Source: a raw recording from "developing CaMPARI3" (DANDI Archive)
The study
CaMPARI is a fluorescent calcium sensor that violet light converts permanently from green to red while calcium is high. Its fluorescence also dims reversibly on binding calcium. To develop CaMPARI3, the authors expressed CaMPARI1 and candidate variants in mice with viral vectors and compared them by two-photon imaging of the living visual cortex.

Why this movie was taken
It is one of many recordings made to compare variants, not chosen for what it shows. Living mouse phpV8-3 (P60), CaMPARI1 variant 8, retro-orbital PHP.N-capsid virus; 950 nm, 150 µm deep by the recording's name. Visual stimulation was given, but its type and timing are not stored. Left: fluorescence; cells with rising calcium should get darker. Right: same area, fall below each pixel's 85th percentile in noise units (1 black, 10 white), so dimming looks white. Excerpt of 59.6 s, 150 frames, 0.4 s apart, each averaging 12 raw frames; 172x172 px crop of a 512x512 field, placed using the authors' traces, so not a random sample. Smoothed in time and space; no motion or bleaching correction. Flickering mottle is noise; movement, bleaching, stray light or vessel shadows can also show. Scale not recorded; the picture may be rotated or mirrored.

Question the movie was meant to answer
Does this variant's fluorescence change in the cortex during visual stimulation, and if so where, when and for how long?

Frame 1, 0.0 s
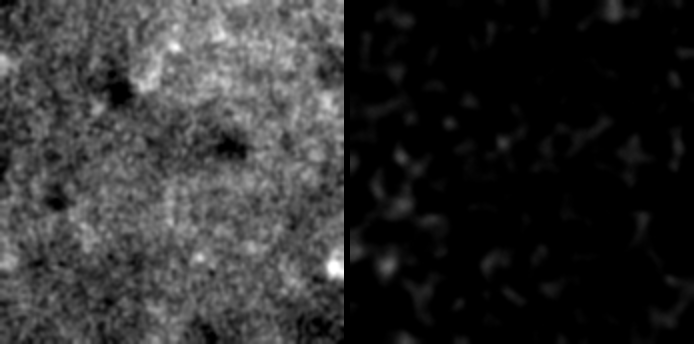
The tissue is upper visual cortex of a living mouse, probably superficial layer 2/3 at this depth, where neuron cell bodies sit in neuropil, a felt of dendrites, axons and synapses. A virus given through the blood has delivered CaMPARI1 variant 8, and the fluorescence comes from cells that took it up and express it. When a neuron fires, voltage-gated channels admit calcium; the sensor binds it and dims, then should recover as pumps and exchangers clear the calcium. The experiment asks whether visual drive produces such dimming, and whether it stays in single cells or spreads through the neuropil, where the processes of many neurons are pooled.

At this moment the neuropil fluoresces as an uneven, fine-grained haze, with few cell bodies standing out. A few compact bright spots may be strongly expressing somata or processes, or autofluorescent deposits. The sharply dark patches, including the one in the close-up, are probably blood vessels or unlabelled cells; darkness in one frame cannot establish high calcium. The dimming map holds only faint, scattered patches near the noise level, slightly denser on one side, so no cell or region is clearly active. The tissue looks near its bright, low-calcium baseline, though the stimulus state is unknown.

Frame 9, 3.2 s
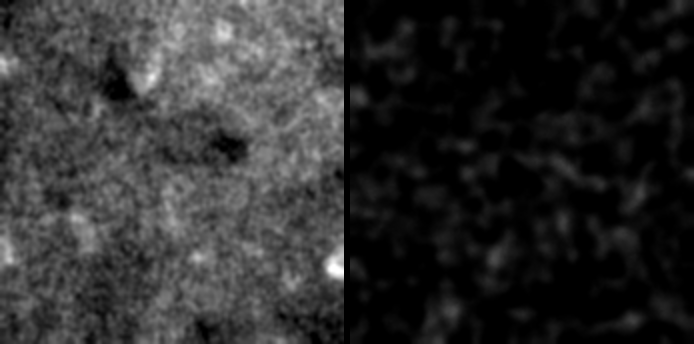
The neuropil begins to dim across the whole field, with no cell body picked out. It holds its bright baseline until about 2.4 s, then loses a little over 1% of its fluorescence by 3.2 s. The dimming map stays sparse until then, apart from one compact patch near the left-hand small dark spot that brightens at 1.6–2.0 s and is gone by 2.8 s; by 3.2 s faint patches have spread nearly everywhere. If this is calcium, it would fit weak, synchronous input entering many dendrites and axons at once, rather than strong firing in a few neurons. The fall is too abrupt for bleaching, but a laser or light change, or blood absorbing light above this plane, could look the same, so it must reverse or repeat to count as a response.

Movement is a poor explanation. The tissue stays aligned from frame to frame, and the fading of the small dark spot on the left is no larger than the noise in plain neuropil. The larger dark patches persist, as expected of vessels or unlabelled cells.

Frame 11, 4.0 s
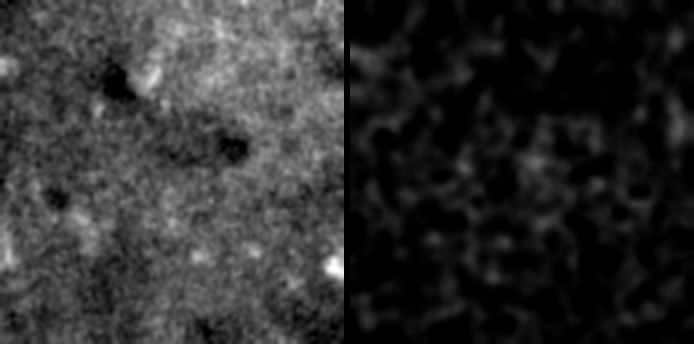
The neuropil dims further and reaches its lowest level so far, about 1.5% below the starting baseline by 3.6–4.0 s. The fall that began after 2.4 s is therefore complete in little more than a second and covers the whole field. Calcium entering many dendrites and axons together could do this, with the sensor dimming faster than pumps and exchangers clear the ion; blood shading or a light change could follow the same course, and the fall has not yet reversed.

The strongest patch lies in the dim zone beside the central dark profile and persists from 3.6 to 4.0 s, but it does not outline a cell body. It could be local processes with a larger share of the input, or noise riding on the general fall. Small bright and dark profiles elsewhere flicker no more than noise would make them, so nothing here requires the tissue to have moved.

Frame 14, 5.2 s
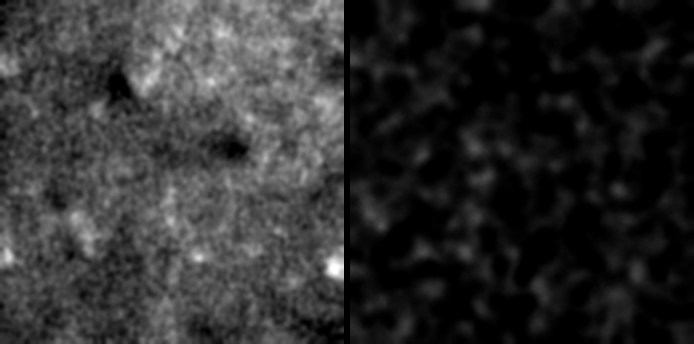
The neuropil stays dimmed, holding a flat plateau about 1.5% below its starting baseline from 4.0 to 5.2 s. A steady level like this could mean calcium entering many dendrites and axons about as fast as it is cleared, as continuing input would maintain; a sustained change in blood shading or in light would look the same.

The patch beside the central dark profile holds through 4.8 s, when it joins a loose loop of weaker patches, and has nearly gone by 5.2 s while the general dimming continues. Loss this quick could be local processes clearing a little calcium, but the loop matches no cell body and noise can make and break such shapes. A small spot nearby remains at 5.2 s, too faint to call an active neuron or process. A thin bright profile below the centre, possibly a neurite, varies only as much as plain neuropil does.

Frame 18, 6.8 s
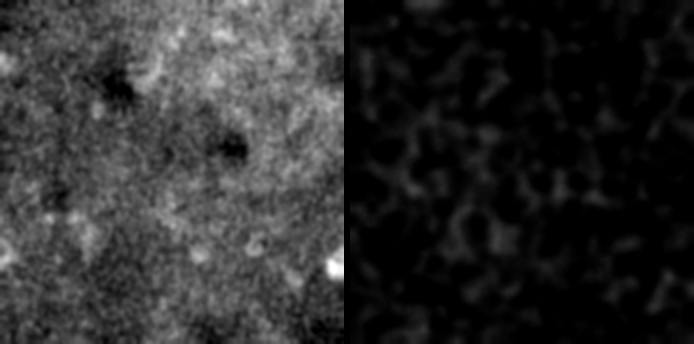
The neuropil remains clearly dimmed and only begins to recover. It is still about 1.4% below its starting baseline at 5.6 s, then brightens slowly to about 1% below it by 6.8 s. Calcium clearance starting to outpace entry in many dendrites and axons would look like this, as would blood shading or a light change beginning to relax.

No neuron shows a convincing response of its own. A faint broken ring appears below the centre at 6.4–6.8 s. A ring could mean calcium rising in the cytoplasm around a nucleus, but this one is barely above the noise, matches no clear cell body in the fluorescence and forms while the field as a whole is recovering. Rings and arcs of this kind also arise when noise is smoothed. A small bright ring that emerges to the lower right may be a labelled cell or process around an unlabelled interior; gaining brightness is the opposite of a calcium response.

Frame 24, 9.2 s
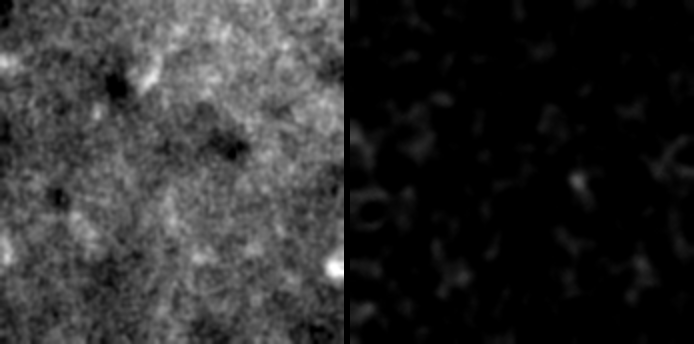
The neuropil recovers from its first dimming. It passes the halfway point at about 7.4 s and is close to its bright baseline by 8.4–9.2 s, so the dimmed spell lasted about four and a half seconds. Full reversal rules out bleaching as the cause and would suit calcium being pumped out of many dendrites and axons together, although blood shading or a light change could reverse too. The broken ring below the centre loses its shape by 7.6 s and has nearly gone by 8.0 s without any cell body emerging.

A small spot just below the central dark profile then dims separately from about 8.4 s and becomes the strongest signal in the map at 8.8–9.2 s, some 6–7% below its usual level. Calcium entering one small process or part of a soma could do this, but no such structure is clear in the fluorescence, and brightenings of similar size have already appeared elsewhere in this noisy field. It needs to recover, and preferably recur, to count as calcium.

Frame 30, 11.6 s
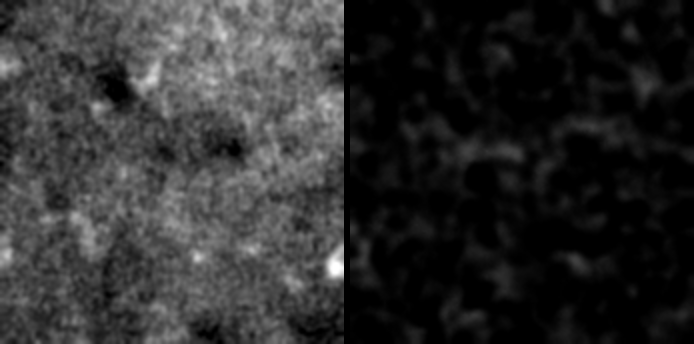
The neuropil loses its one compact signal and enters a second widespread dimming. The field falls gradually from about 9.6 s, passes halfway near 10.8 s and is almost 1% below its recent bright level by 11.6 s, more slowly than the first fall. Weak shared input admitting calcium into many dendrites and axons fits, but so do blood shading and a light change. By 11.6 s the strongest arcs lie along the upper edge of the central dark profile and over a dim patch beside it; they match no cell.

The spot below the central dark profile holds through 10.0 s, weakens and breaks up at 10.4–10.8 s, and has gone by 11.6 s. Lasting about two seconds and then recovering, it behaves as a brief calcium rise in one small process might, with pumps and exchangers clearing the ion. It dimmed while the neuropil around it was bright, so it was not part of the shared spell. But no neurite or soma is visible there, and noise produces brightenings nearly as strong, so it remains a weak candidate.

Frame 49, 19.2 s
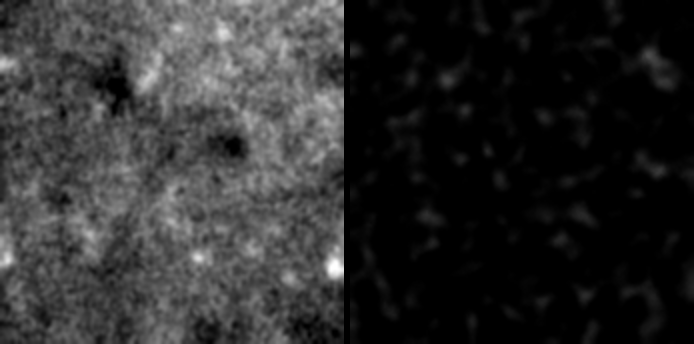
The neuropil stays dimmed until about 14.4 s, then returns to its bright baseline by 16.0 s and holds it to about 18 s. This second spell lasted about four seconds, like the one that began near 3 s, and its reversal again argues against bleaching. The strongest patches change place between frames, which suggests noise on a small shared fall. Weak, pooled calcium entry into many dendrites and axons could cause that, but so could blood shading or a change in laser power.

By 19.2 s the field is starting to fall once more, so a third spell may be beginning. Movement does not explain these changes: the tissue remains aligned, and the small dark spot on the left flickers as plain neuropil does, without regard to whether the field is dim or bright.

No neuron clearly responds. A compact spot at the upper edge of the central dark profile at 16.8 s is gone by 18.0 s. By 19.2 s a patch forms near the right-edge dark area, where a weaker one lay at 11.6 s; without a visible soma, it is only a candidate.

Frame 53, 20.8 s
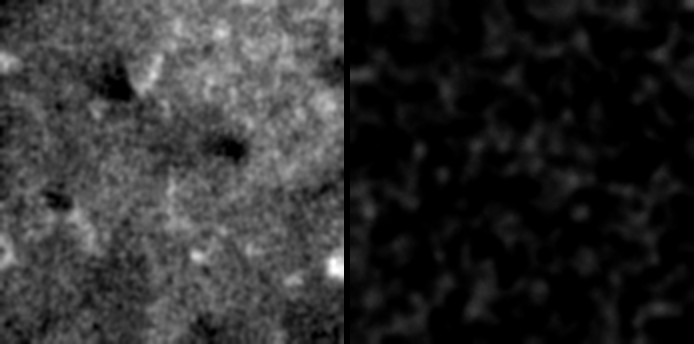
The neuropil enters a third spell of faint, widespread dimming, still with no single neuron standing out. The field falls steeply around 19.4 s and is about 1% below its bright level by 20.8 s, when weak dimming covers most of it. Similar spells began near 2.8 and 10.8 s, so the spacing is roughly eight seconds. Repeated visual drive, admitting a little calcium into many dendrites and axons at once, could produce this, but without the stimulus times that is a guess, and slow laser or light fluctuations remain possible. The patch near the right-edge dark area breaks up by 19.6 s and is lost by 20.0 s, too brief and shapeless to keep as a candidate cell.

The small dark spot on the left, the arc beside the upper dark patch and the thin possible neurite below the centre all look sharper here, but each varies within the noise and they do not rise and fall together. A depth shift is therefore not needed to explain the dimming.

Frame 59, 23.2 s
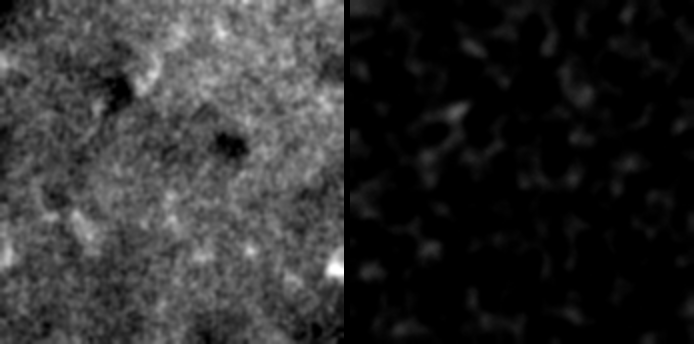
The neuropil reaches the bottom of its third dimming and starts to recover. The field is lowest at about 21.2–22.0 s, roughly 1% below its bright level, then brightens quickly and is about halfway back by 23.2 s. From half-fall to half-recovery the spell lasts about three and a half seconds, a little shorter than the earlier two. That would suit pooled calcium entry into dendrites and axons followed by clearance, but blood shading or a slow fluctuation in laser power could look the same. The dimming gathers at 21.6–22.4 s in the dim zone beside the central dark profile, where the first spell was also strongest, so local processes there may share more of the input, or vessel shading may be heavier there.

A compact patch with a broken loop forms at 22.8–23.2 s below the upper dark patch. A thin bright process, possibly a neurite, appears within the loop, but no soma does, and the loop is faint enough to be noise. It is unlikely to be an active cell.

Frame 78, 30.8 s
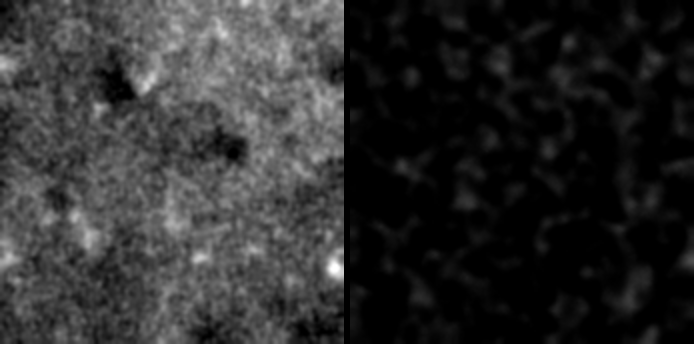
The neuropil completes its third recovery and begins a fourth weak, widespread dimming, about when the earlier spacing predicted. It is near its bright baseline from about 23.6 to 26.8 s, falls at about 27.5 s, and stays a little under 1% lower to 30.8 s. With falls near 3, 11, 19.5 and 27.5 s, about eight seconds apart, a regular driver looks more likely than chance. Repeated visual input admitting a little calcium into many dendrites and axons would fit: in closely similar CaMPARI recordings, drifting gratings lasting 4 s alternated with 4 or 8 s of grey screen (PMC9871923). Whether that protocol was used here is not recorded. Blood is the main alternative. In other work gratings also lowered the two-photon fluorescence of plain GFP in visual cortex, attributed mostly to vessels absorbing light (PMC12119086), and cortical vessels fluctuate on their own at about 0.1 Hz (PMC8270975). These frames cannot separate calcium from blood or a cyclic light artefact.

No single neuron joins in. The loop below the upper dark patch has gone by 24.4 s, and faint streaks at 28.4 s match no visible neurite and do not last.

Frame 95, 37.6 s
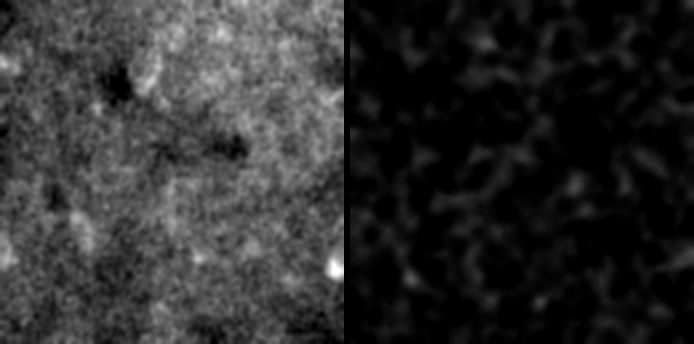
The neuropil recovers from its fourth weak dimming and enters a fifth. The field brightens within about a second around 31.1 s, holds its bright level from 32 to 34.8 s, and falls again near 35.4 s in two steps, reaching its lowest at 37.6 s. This keeps the roughly eight-second rhythm, which strengthens the case for a regular driver. Repeated visual input with calcium entry and clearance in many dendrites and axons fits. The quick recovery might favour calcium over blood volume, which usually relaxes over seconds, but it does not exclude blood. The dark, probable vessel profiles do not visibly widen, though vessels above this plane could still shade it. A cyclic light artefact also remains possible.

No neuron stands out. A patch to the right of the upper dark profile dims by about 5% at 31.2 s, shrinks by 33.2 s, is lost by 34.4 s and matches no soma. The small dark spot on the left is distinct at both 35.2 and 37.6 s, despite very different dimming, so movement does not explain the spells.

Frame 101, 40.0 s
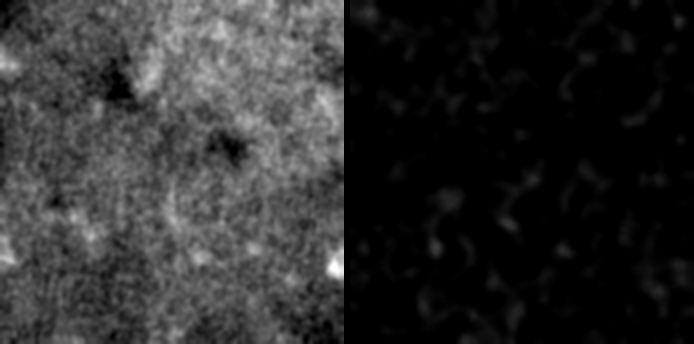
The neuropil recovers from its fifth weak dimming, again without a convincing response from any single neuron. Dimming stays broad through 38.8 s, thins at 39.2 s and is sparse by 39.6–40.0 s, so most of the return takes about a second, and the spell lasted about four. Calcium clearance from many dendrites and axons at once could do this after shared input ends. Blood shading or a light fluctuation could also reverse, though the field brightens as a whole rather than simply slipping under the map's threshold.

A short streak in the dim zone beside the central dark profile strengthens at 38.0–38.4 s and is gone by 39.2 s. The same zone gathered signal at 21.6–22.4 s. No neurite is visible there, so a slightly larger share of the pooled dimming or of vessel shading is likelier than a repeatedly active process.

The arc beside the upper dark patch blurs and the possible neurite below the centre sharpens during the recovery, but neither changes more than noise allows and the tissue stays aligned, so movement need not contribute.

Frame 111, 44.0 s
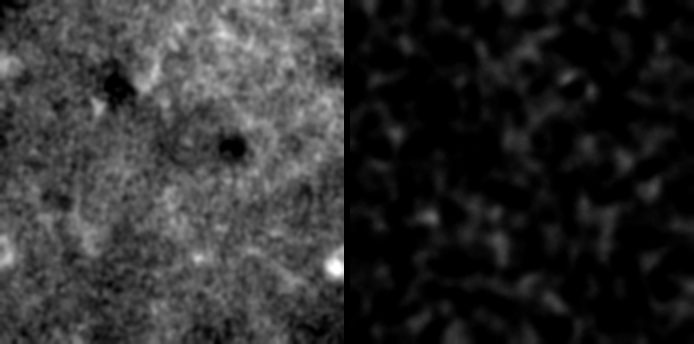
The neuropil rests near its bright, low-calcium baseline and then starts a sixth weak, widespread dimming, again about when the rhythm predicted. The map stays sparse through 42.0 s; faint patches multiply at 42.8–43.2 s and strengthen across most of the field by 44.0 s, when the fluorescence is about 1% lower. This build-up over about a second would suit shared input admitting calcium into many dendrites and axons, but vessel shading or a cyclic light change could follow the same course. Another on-time onset supports a regular driver without identifying it.

No neuron stands out. Two small arcs above the central dark profile at 44.0 s hint at a ring, but they match no clear soma and appear only at the end. The small profiles elsewhere, including a ring-like bright one at the left edge that may be a labelled cell or process, flicker without the tissue shifting detectably, so movement does not account for this onset.

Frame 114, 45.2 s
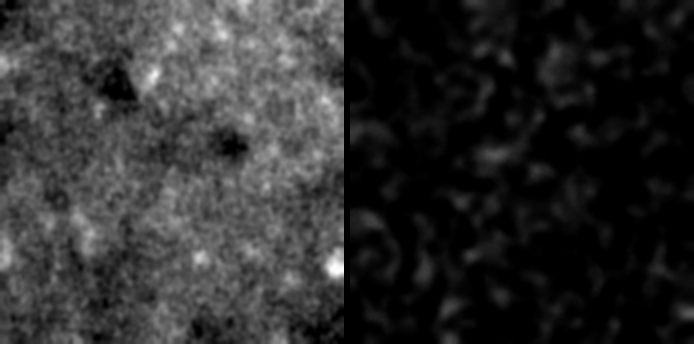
The neuropil holds its sixth weak dimming, which hardly deepens after 44.0 s and eases a little by 45.2 s, mainly to the right of the central dark profile. A fall over about a second followed by a plateau could be calcium entering many dendrites and axons while clearance keeps pace, but vessel shading or a light change could still do the same.

The two arcs, well above the central dark profile, join by 44.8 s into an uneven loop around a small gap, with a broader patch above. Calcium in a cell's cytoplasm around its nucleus could make such a loop, but it fades by 45.2 s and the fluorescence shows no soma there, so it is a weak candidate.

The strongest patch at 45.2 s is again in the dim zone beside the central dark profile, where the first, third and fifth spells also gathered. This hints that the zone takes a slightly larger part in the pooled dimming, or lies under more vessel shading. No single process is visible there, and the tissue shows no movement that would explain it.

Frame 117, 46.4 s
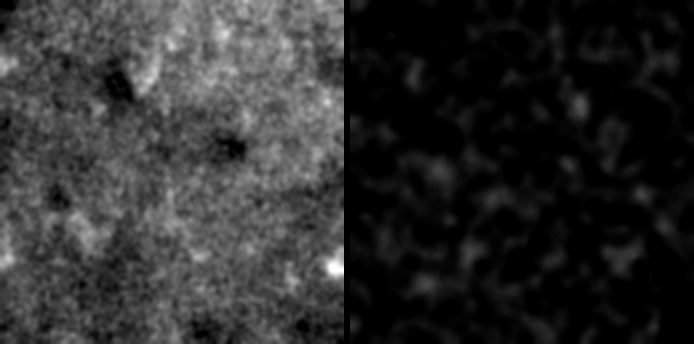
The neuropil stays in its sixth weak dimming. Faint patches still cover much of the field at 46.4 s, about three and a half seconds after onset, with no deepening and no clear return. Sustained calcium entry balanced by clearance in many dendrites and axons could hold such a plateau, but vessel shading or a light change could too.

No neuron stands out. The loop above the central dark profile breaks into changing arcs and is gone by 46.4 s, so it can be dropped as a candidate cell. A compact spot directly above that profile appears only at 46.4 s, out of a looser arc at 46.0 s, and matches no visible soma. The patch in the dim zone beside the profile also fades.

A compact bright profile below the centre fades as well. That could be the sensor dimming on calcium in one labelled process, but the change is within the noise of this field, and the neighbouring profiles show no shared shift that would point to movement.

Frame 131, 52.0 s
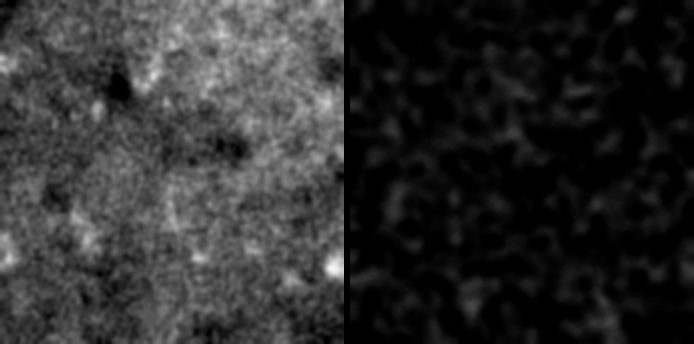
The neuropil recovers from its sixth weak dimming and enters a seventh. The field brightens around 47.2 s, reaches its highest level of the recording so far at 48.0 s, eases slightly over the next three seconds, and falls again around 51.4 s to cover most of the field with faint dimming by 52.0 s. The sixth spell lasted about four seconds, half of the eight-second cycle. Visual stimulation alternating equally with rest, admitting calcium into many dendrites and axons and then letting them clear it, would suit that timing. But this remains a guess, and vessel shading or a cyclic light change also fits.

No single neuron stands out. The patches at 52.0 s do not repeat those at 46.4 s, as expected of noise on a small shared fall rather than the same cells being driven each time. A faint patch over the bright profile at the right edge at 51.2 s is gone by 52.0 s. The tissue stays aligned across the fall, so movement does not explain this onset.

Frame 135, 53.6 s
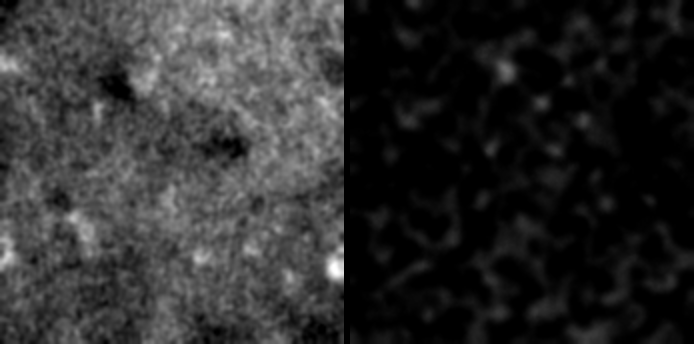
The neuropil stays in its seventh weak, widespread dimming, with faint patches still covering most of the field at 53.6 s. The upper half becomes more broken, as haze gives way to a few small spots. Continued calcium entry balanced by clearance in many dendrites and axons would hold such a level, but vessel shading or a light change still would too.

One candidate stands out: a loose band near the arc beside the upper dark patch condenses from 52.8 s and is the strongest signal by 53.6 s, about 6% below its level at 52.0 s. It overlies the arc's upper part, so calcium rising in one labelled process could dim it there. However, a brightening at least as strong appears elsewhere in the field at the same moment, and this arc has flickered in shape throughout, so noise on a bright, thin profile is an equally good explanation. The candidate must recover, and preferably return with later spells, to count as calcium.

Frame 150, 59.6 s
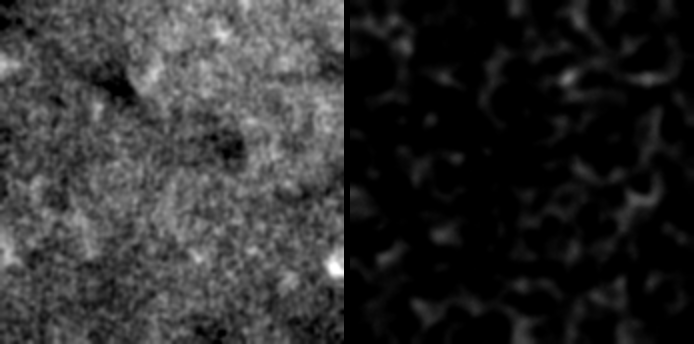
The neuropil recovers from its seventh weak dimming, then dims again at the very end. Dimming is broad at 54.4 s, the field brightens around 55.2 s, and it stays near baseline from 55.6 to 58.8 s apart from a slight sag at 57.2–58.0 s. It falls again from 59.2 s, when an eighth spell was due. The last frame is grainier, probably because smoothing has no later frames to average, so its sharper streaks may be noise, but the field as a whole has already lost over 0.5%.

The patch on the arc weakens by 54.4 s and is gone by 55.6 s, as both a brief calcium rise and noise would do, and the arc's shape keeps varying, so it stays unproven. A patch near the right-hand dim band persists from 57.6 to 58.4 s but matches no soma.

Over the minute, no neuron responds convincingly. The neuropil dims by about 1% every eight seconds and stays dim for about four. The whole field falls together and, outside the darkest profiles, in proportion to its brightness. Shared visual input could cause this through calcium, or through blood absorbing more light; a cyclic change in laser power is not excluded.

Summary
CaMPARI1 variant 8 reports calcium in neurons of the living visual cortex. When activity admits calcium, the sensor binds it and dims, then brightens as pumps and exchangers clear the ion. Most fluorescence here comes from neuropil, the felt of dendrites, axons and synapses, with few recognisable cell bodies. Persistent dark profiles are probably vessels or unlabelled cells.

The neuropil dimmed weakly across the whole field every eight seconds, spending about half its time bright and half dim. Its falls passed halfway near 2.9, 10.8, 19.4, 27.5, 35.4, 43.1 and 51.4 s, each 0.8–1.2% deep (the first reached 1.5% below the opening baseline) and lasting 3.6–4.5 s, with most edges taking one to two seconds. An eighth fall was under way at 59.6 s. Every completed spell reversed, which rules out bleaching as the cause.

No neuron responded convincingly. Compact signals, such as the spot below the central dark profile at 8.4–10.4 s and the patch on the arc at 53.6 s, matched no stable cell, did not recur with the rhythm, and were about as large as the brightenings that noise produces. No sideways movement was detectable and small profiles flickered no more than noise allows, although slight depth changes could escape notice.

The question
The movie answers this partly. Fluorescence does change: a reversible dimming of about 1% covers the whole field at once, for about four seconds in every eight. The frames at 3.6–5.6 s, 44.0–46.4 s and 52.0–54.4 s show it best, against sparse maps at 9.2, 42.0, 48.0 and 56.0 s. No local pattern repeats reliably from one spell to the next, although the dim zone beside the central dark profile falls slightly more, about 1.5%.

The timing makes visual stimulation the likeliest driver. In closely similar CaMPARI recordings, gratings in eight directions, shown five times, lasted 4 s and were followed by 4 or 8 s of grey (PMC9871923); forty 8 s cycles would nearly fill this recording's 9,640 raw frames. Another recording from this mouse and one from a variant 10 mouse show the same rhythm at nearly the same point in the count from their starts, while two other variant 8 mice show it weakly or not at all. But the stimulus times are missing, and a stimulus-locked fall need not be calcium: gratings also lower the fluorescence of calcium-insensitive GFP, attributed mostly to vessels (PMC12119086). Stray light added evenly is unlikely, because brighter areas lose more, in proportion to their brightness; blood absorption, a laser change and uniform neuropil calcium would all scale this way. The movie gives no convincing single-cell response, but this small, noisy crop cannot show that the variant fails to report one.

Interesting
1. The neuropil dims on an eight-second cycle with nearly equal bright and dim halves. I am sure of the rhythm, fairly confident that it follows the stimulus, and unsure whether calcium or blood carries it. Steep edges and flat floors lean slightly toward calcium. Recovering stimulus times, recording without stimulation and adding a calcium-insensitive fluorophore would separate these.

2. Dimming spreads through neuropil without visible somatic responses. In other work, neuropil in this layer responds to gratings more reliably than nearby cell bodies and coherently over at least 200 µm (PMC5519560), so shared input could dominate over local firing; weak expression and noise could also hide the cells. My confidence is low. Motion-corrected traces from many trials, with somata marked by a nuclear label, would test this.

3. A compact profile at the right edge stays bright throughout. It could be a heavily expressing cell or process, or an autofluorescent deposit. I am sure it persists but not what it is. It falls by about 0.9% in the dim phases, close to the neuropil, but its noise is too large to say whether it dims itself or only carries the haze around it. Emission spectra or lifetime would identify it; if it is autofluorescent, a longer trace would test for light or blood changes, which should dim it in proportion with the neuropil.

